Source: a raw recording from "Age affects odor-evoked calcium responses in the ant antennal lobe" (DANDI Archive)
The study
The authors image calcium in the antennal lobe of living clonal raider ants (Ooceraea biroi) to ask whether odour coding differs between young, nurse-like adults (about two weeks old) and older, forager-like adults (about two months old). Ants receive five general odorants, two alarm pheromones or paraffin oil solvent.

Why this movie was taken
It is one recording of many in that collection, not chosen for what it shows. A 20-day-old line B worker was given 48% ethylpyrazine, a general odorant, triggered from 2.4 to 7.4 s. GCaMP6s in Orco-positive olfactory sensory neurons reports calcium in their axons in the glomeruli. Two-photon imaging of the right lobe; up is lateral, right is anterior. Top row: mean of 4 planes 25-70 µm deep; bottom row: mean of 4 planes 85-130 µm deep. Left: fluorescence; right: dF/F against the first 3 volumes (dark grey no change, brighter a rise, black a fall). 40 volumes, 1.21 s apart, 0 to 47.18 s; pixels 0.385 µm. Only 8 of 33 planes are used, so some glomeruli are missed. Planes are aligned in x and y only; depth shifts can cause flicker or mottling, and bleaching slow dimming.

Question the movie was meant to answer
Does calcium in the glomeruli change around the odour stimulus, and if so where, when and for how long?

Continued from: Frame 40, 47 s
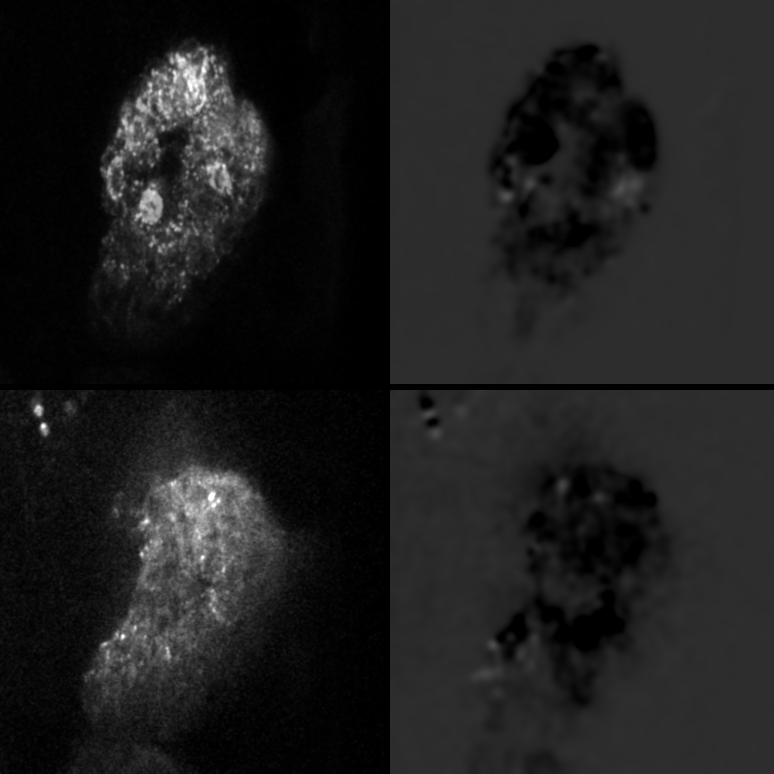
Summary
In the ant's antennal lobe, Orco-positive sensory neurons carry odour signals from the antenna to glomeruli. Spikes admit calcium into their terminals, so GCaMP6s reports sensory input. At 0 s the terminals had uneven resting fluorescence, with two bright medial glomeruli. With odour triggered from 2.4 to 7.4 s, most axons showed no distinct rise. A faint posterior-edge patch at 4-6 s faded by 7 s and was probably movement. At 7 s one small group of axons beside the anterior bright glomerulus took up calcium, while the tissue around it was still in place.

Around 8 s the brain probably shifted in depth: a ring-shaped glomerular rim entered the deep planes and patchy dF/F losses spread. By 17-18 s the shallow terminals had nearly returned, and only small movements followed. The anteromedial rise outlasted all of this, declining slowly from about 40% above its start at 18 s to about 18% at 47 s while the lobe dimmed by about a fifth.

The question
Yes, in one place. Calcium rises in one compact patch about 11 micrometres across, the size of one or a few glomeruli, at the anteromedial border of the anterior bright glomerulus in the shallow planes. It starts at about 7 s, nearly 5 s after the trigger, and is still present at 22, 34 and 47 s. Displacement inflates its size at 10-15 s but does not explain its onset or persistence. A similar place brightens late and for tens of seconds in a second ethylpyrazine trial of this ant and in two other ants, but not in this ant's solvent trial. That this is the same receptor-defined glomerulus in each is likely, not proven. No other sampled site shows a convincing response, although the shift at 8 s and the unsampled planes could hide some.

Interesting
1. The response greatly outlasts the 5 s pulse (18, 34 and 47 s). Ethylpyrazine may linger at the antenna, or these neurons may keep firing; in flies some sensory axons also respond beyond odour offset (PMC5960692). I am fairly confident of the duration, not its cause. Measuring odour at the antenna with a photoionisation detector while recording from single sensilla would separate the two.

2. The brain shifted near odour offset (8 s). I am fairly confident of the movement, but no comparable shift came at that time in the other three ethylpyrazine recordings, so coincidence is likelier than a motor reaction to the odour. Repeated odour, solvent and no-pulse trials with muscle or antennal video would test it.

3. Losses beside the dark core and in the anterior-lateral bulge remain at 47 s, but probably differ in cause. The first began abruptly with the shift and fluctuates, which suggests displacement. The second grew gradually to about the level of the whole lobe, and a smaller loss appears with solvent, which suggests bleaching. Reduced tonic input or presynaptic inhibition is possible, with low confidence. A second, calcium-independent fluorophore with full three-dimensional registration, then GABA-receptor blockade, would distinguish these.

